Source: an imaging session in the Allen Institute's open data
# A motor cortex neuron gains a burst, keeps it for two minutes, and loses it

For twenty trials, a neuron in the motor cortex of a mouse was on average no more active just after a trial began than just before, although its own activity was what brought the water. Then, less than three minutes into the task, it began to burst as trials opened, and its start response became the strongest among 750 cells. Seventeen trials later the burst disappeared, just as the mouse stopped drinking.

The cells beside it did not follow it. A few scattered cells did: ones that had already tended to fire with it before the task began. And when the neuron was probed with light afterwards, it responded no more strongly than before. The session suggests that a circuit can meet a new demand quickly by calling up an existing pattern of activity, perhaps a movement command, more strongly and at a new moment.

## The circuit and the task

Layer 2/3 of motor cortex combines input from sensory cortex, thalamus and other frontal areas, and passes it to deeper cells that project to the brainstem and spinal cord. Its excitatory neurons connect sparsely to one another and densely to local inhibitory cells. In ordinary motor learning it is hard to say which of these neurons matter. A brain-computer interface settles that by making reward depend on one chosen cell, the conditioned neuron.

Here that cell lay 140 µm deep in the primary motor cortex of an eight-month-old female mouse. It was imaged 58 times a second along with 749 other cells. A virus supplied a calcium indicator to neurons in general, so some of these cells may be inhibitory. The light-gated channel ChRmine and a second indicator were expressed genetically in the lineage of cells that make the glutamate transporter VGLUT2. The records do not say how much earlier training the mouse had, or how thirsty it was.

Each trial began with a water port withdrawing, followed about 0.2 s later by a tone. Whenever the conditioned neuron's fluorescence exceeded a threshold, the port stepped back towards the mouth, faster for stronger activity. If it arrived within ten seconds, a lick released water. The mouse earned 40 rewards in 43 trials over 5.7 minutes. The activity above threshold needed for full port speed was raised four times, to 2.1, 3.1, 3.9 and finally 5.5 times its starting level.

About three minutes of rest preceded the task. Before the rest and again after the task, a laser stimulated 51 cells in random order, including the conditioned neuron. Only these 51 were followed during stimulation. Activity is given below as percent above baseline fluorescence, or in units of each cell's own standard deviation (SD). Distances are approximate, and are given as fractions of the long side of the imaged field.

## The conditioned neuron acquires a burst at trial start

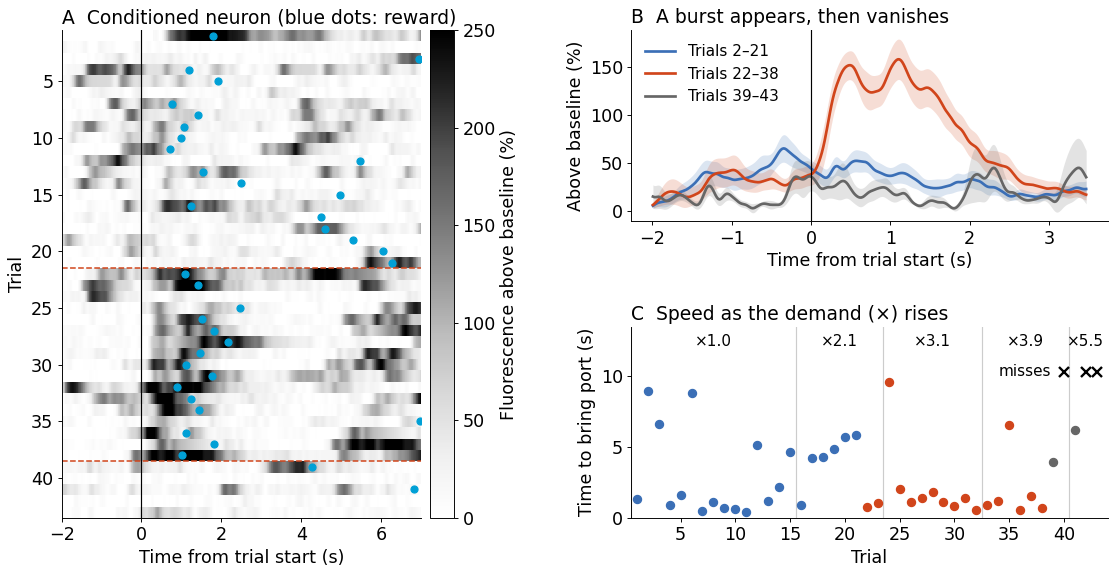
The first rewards needed no learning. At the starting setting, the neuron's activity at rest would have delivered the port in 92% of ten-second stretches. In trials 2–21 the cell was about as active in the second before a trial (47% above baseline) as in the second after the tone (44%). When the demand doubled at trial 16, the median time to bring the port lengthened from 1.4 to 4.6 s, partly because the neuron also grew quieter.

After five slow trials in a row, the neuron changed. In trials 22–38 it averaged 141% above baseline after the tone, against 33% before the trial. A shift this large arose in only 2 of 10,000 shuffles of trial order. The burst was half grown a quarter of a second after the trial began, just as the tone sounded, so the withdrawing port is the more likely trigger. The onset looks abrupt, although isolated bursts had occurred on trials 1 and 16, and a step fits the data only a little better than a steady climb.

The neuron's events also grew. Their median peak was 133% at rest, 132% in the early trials and 206% in the later ones. The port now arrived in a median of 1.1 s, even as the demand rose to nearly four times its starting level. Replayed at the same threefold demand, the early activity would have brought the port within 2.5 s on 2 of 20 trials, and the later activity on 15 of 17. Discounting a slow brightening of the cell lowers the second figure only to 14.

The mouse got no more water for this: 8.0 rewards a minute early and 7.9 later. The neuron was keeping up with a rising price, and its lingering activity sometimes delayed the next trial, which waited for it to fall quiet. Learning within minutes is typical of this task (Daie et al., 2026, preprint), though in that study the gain came mainly around reward, with little change early in the trial. A plausible trigger here is the session's first long run of slow trials. One session cannot separate that from the simple accumulation of practice.

## A few old partners follow, and its neighbours do not

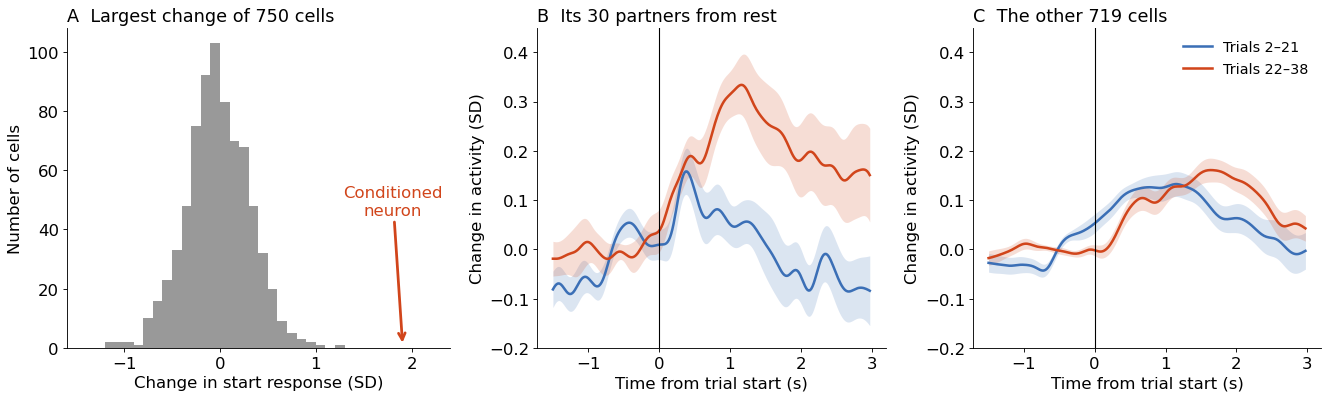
The conditioned neuron's start response, meaning its rise from just before the trial to just after the tone, grew by 1.9 SD. That was the largest change among all 750 cells, the next being 1.3 SD, and it took the neuron from 541st place to first. A low starting place is expected, since conditioned neurons are usually chosen for weak start responses (Daie et al., 2026). The neuron also ranked first on its trend over the whole task, so the result does not depend on where the session is divided. Only five other cells gained reliably and five lost, where chance gives about three each way. The population's average start response stayed flat or fell slightly. A general rise in arousal should have lifted many cells, and so should not look like this.

Yet the neuron did not change alone. Its 30 strongest partners at rest were only weakly correlated with it (0.17 on average), and they were identified without reference to the task. Their start response rose from 0.09 to 0.25 SD, while that of the remaining cells went from 0.12 to 0.09 SD (p = 0.003 for the difference). Five of the 30 supplied most of this gain. It held when only fast trials were compared, so earlier rewards do not explain it. The partners' first brief response to the trial start was much the same throughout. What they added was activity sustained through the following second.

These partners lay no closer to the conditioned neuron than other cells did. Its 30 nearest neighbours showed no gain at all, whereas Daie and colleagues, pooling many sessions, found larger changes near the conditioned cell. The neuron here sat at the edge of the field, so only part of its neighbourhood was visible.

The likely mechanism is that some input already shared by the neuron and its partners came to be switched on at trial start. That would explain why correlations at rest partly foretold who would change. It does not explain why the rewarded cell gained more than ten times as much as its average partner. It may simply be the cell most strongly driven by that input, or its own synapses may have strengthened. Together the other cells predicted 35% of its moment-to-moment variance in held-out stretches of the task, leaving most of it unexplained.

## The burst leaves when the drinking stops

In the last five trials, the neuron's activity after the tone fell to 22% above baseline. All three misses of the session came in these trials. The collapse began on trial 39, before the final rise in demand, so that rise did not start it.

Licking collapsed at the same time. A reward had typically drawn 11 licks within two seconds, a number that had been slowly declining. The last two rewards drew two licks and one. The start response of the whole population also shrank, from 0.10 to 0.03 SD, though five trials make that a fragile estimate. The tissue had not gone silent or out of view. The population still responded at full strength to the last two rewards, and the conditioned neuron still produced occasional large events, mostly seconds too late.

The simplest reading is that the mouse had drunk enough, although a fault in water delivery cannot be excluded. Either way, the burst was not an automatic response to the start of a trial. It seems to have required drive from an engaged animal.

That drive may have been a movement command. On 15 occasions the mouse touched the port between rewards and received nothing. Around those touches the neuron rose from 35% to 96% above baseline, and the population rose too. Yet the neuron was usually nearly quiet, at 17%, towards the end of rewarded licking.

The mouse's own timing also changed over the session. It was already touching the port as the trial opened on 11 of the 20 early trials, mostly before trial 15, but on only 1 of the 17 later ones. Before those 11 trials the neuron stood at 66% above baseline, against 25% before the other nine. This masked a small early start response, though the neuron's gain remains the largest without these trials. My guess is that it takes part in starting an action directed at the port, and that the mouse learned to make that action on cue. No measurements of the limbs or face were available to test this.

## The population peaks at reward and then falls quiet

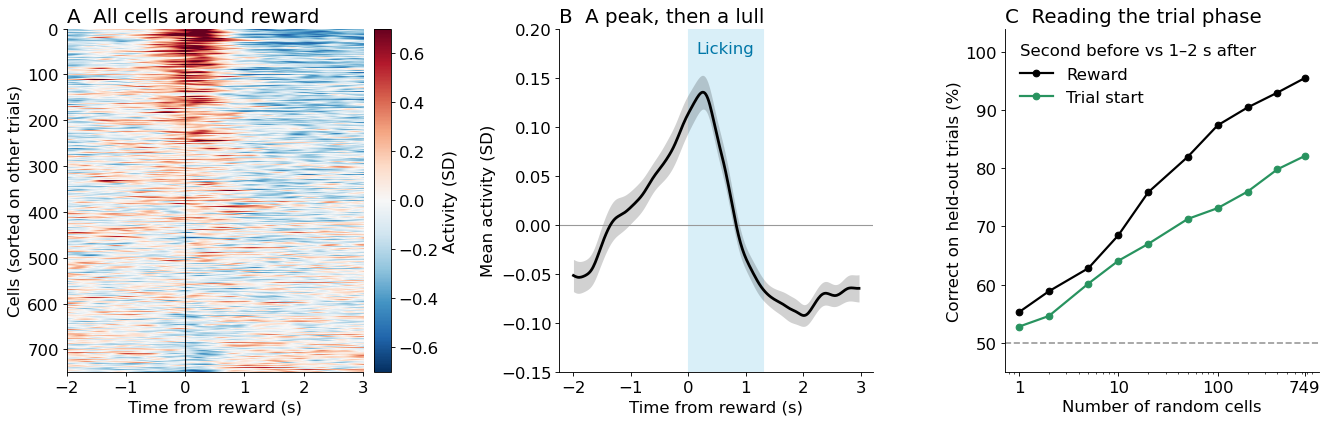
Reward engaged more of the surrounding circuit than the start of the trial did. In the first 0.7 s of a trial, 55 cells (7%) rose above their level in the preceding second and 4 fell below it. The same comparison at reward gave 90 and 21. Activity was already climbing as the port approached, so around the rewarded lick 139 cells (19%) stood above their usual level and 34 (5%) below it. Chance would give about four cells in each direction.

Average activity peaked 0.3 s after reward. It then fell steeply while the mouse was still licking, at about eight licks a second in bouts lasting 1.3 s, and reached its minimum at 2 s. Between one and two seconds after reward, 97 cells (13%) were below their usual level and only 13 (2%) were above it. Stricter removal of the background glow from surrounding fibres left 131 cells in the peak and 84 in the lull.

These cells therefore seem more concerned with getting to the water than with rhythmic licking. Indeed, on 12 slow trials, average activity climbed almost to the height of the reward peak within two seconds of the start, well before any water came. The lull need not mean active inhibition. Only 33 cells fell below their level in the second before a trial, so much of the apparent suppression is probably a withdrawal of excitation.

The signal was uneven but widely shared. On held-out trials, 10 random cells told the second before reward from the lull with 68% accuracy. Fifty cells reached 82%, 100 reached 87%, and the whole population 95%. The best single cell, chosen on separate trials, roughly matched 50 random ones, yet without its best 100 cells the population still reached 90%. The whole population told apart the same windows around trial start 82% of the time, probably helped by the rewards that arrived early on fast trials.

## Shared activity is weak and hardly local

Two cells in the same part of the field were only slightly more alike than two cells at opposite ends. During the task, pairs within about a sixth of the field had an average correlation near 0.017, and pairs more than a third of the field apart about 0.011. At rest the values were about 0.026 and 0.02. Only immediate neighbours stood out, at 0.04 to 0.05, and some of that is probably light shared between adjacent cells. Measurement noise lowers all these values, so the flatness of the profile matters more than its height.

This fits the scattering of the conditioned neuron's partners. Cells that work together here appear to be interleaved with cells doing other things, as expected if widely branching axons each drive a small selection of the cells they pass.

## Light aimed at a cell briefly dims its surroundings

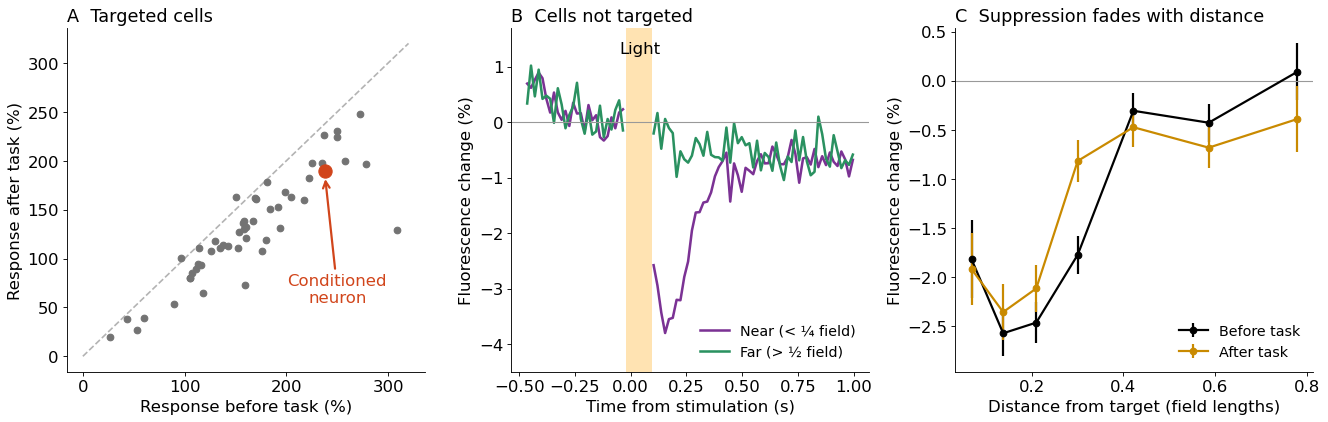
Stimulation revealed a spatial order that the correlations did not. A light pulse of about a tenth of a second drove every one of the 51 targets, by a median of 159% before the task. Excitation almost never spread detectably. Of 2,550 possible directed pairs, only one showed clear excitation both before and after the task. Those two cells were the closest pair of all, so stray light is as likely an explanation as a synapse.

Beyond the target's immediate neighbours, the typical effect was negative. Cells within a quarter of the field dimmed, reaching 3.8% below their preceding level at 0.15 s and recovering by about 0.4 s. Averaged over the dip, they fell by 2.4% before the task and 2.2% after it. Cells more than half a field away fell by only 0.3% and 0.6%. Near cells were suppressed more than far ones for 43 of the 51 targets before the task, and for 38 after it. The effect was three to five times larger in cells that happened to be active when the light came on, as expected if firing was being interrupted.

The probable route runs through inhibitory interneurons to many surrounding cells. Stimulating groups of cells gives a similar picture, with excitation confined to tens of micrometres and suppression beyond, in motor cortex (Daie et al., 2026) and visual cortex (Oldenburg et al., 2024, Nature Neuroscience). Here the target itself may not be what recruited the inhibition, because the ten weakest targets, responding about a third as strongly as the ten strongest, left dips at least as deep. The light may also have fired unmonitored cells, since the records list four per pulse, or axons from the thalamus, whose neurons also make VGLUT2.

Stray light from the laser was about equal in near and far cells, so it is unlikely to explain the difference. But the dip recovered faster than a calcium signal normally decays, which suggests a rebound in firing or some non-synaptic contribution. If a single cell can evoke such suppression, it could become very active without carrying its neighbours along.

## The burst leaves no clear trace in the neuron's excitability

If the conditioned neuron had become easier to fire, the same light should have driven it harder after the task. Its response was 238% before and 190% after, a ratio of 0.80. The median ratio across the targets was 0.82. The general decline probably reflects poorer imaging, as the water under the microscope objective was running out. The cells otherwise kept their order of responsiveness well (correlation 0.88).

One measure points the other way. In absolute brightness the neuron's response held steady while the typical target's faded by a third. But its baseline also brightened by about a fifth, which a small shift in focus could produce.

Its response to stimulation of the other 50 targets showed no change either. Their average effect on it was −2.1% before the task and −1.6% after, a difference well within the noise, and no more individual effects changed than chance predicts.

This is limited evidence against local plasticity. Fifty cells are a tiny sample of a neuron's possible inputs, strong stimulation could hide a modest change in threshold, and the second test began more than five minutes after the burst had gone. Across days and many mice, Daie and colleagues did find altered connections, especially among cells active before trials begin. What this one session shows is that a neuron can become the strongest start responder in its field within minutes, with a few earlier partners gaining alongside it, and lose the response just as quickly. A change in when and how strongly its inputs fire would be enough to account for that. Where in the brain that change was made remains unknown.

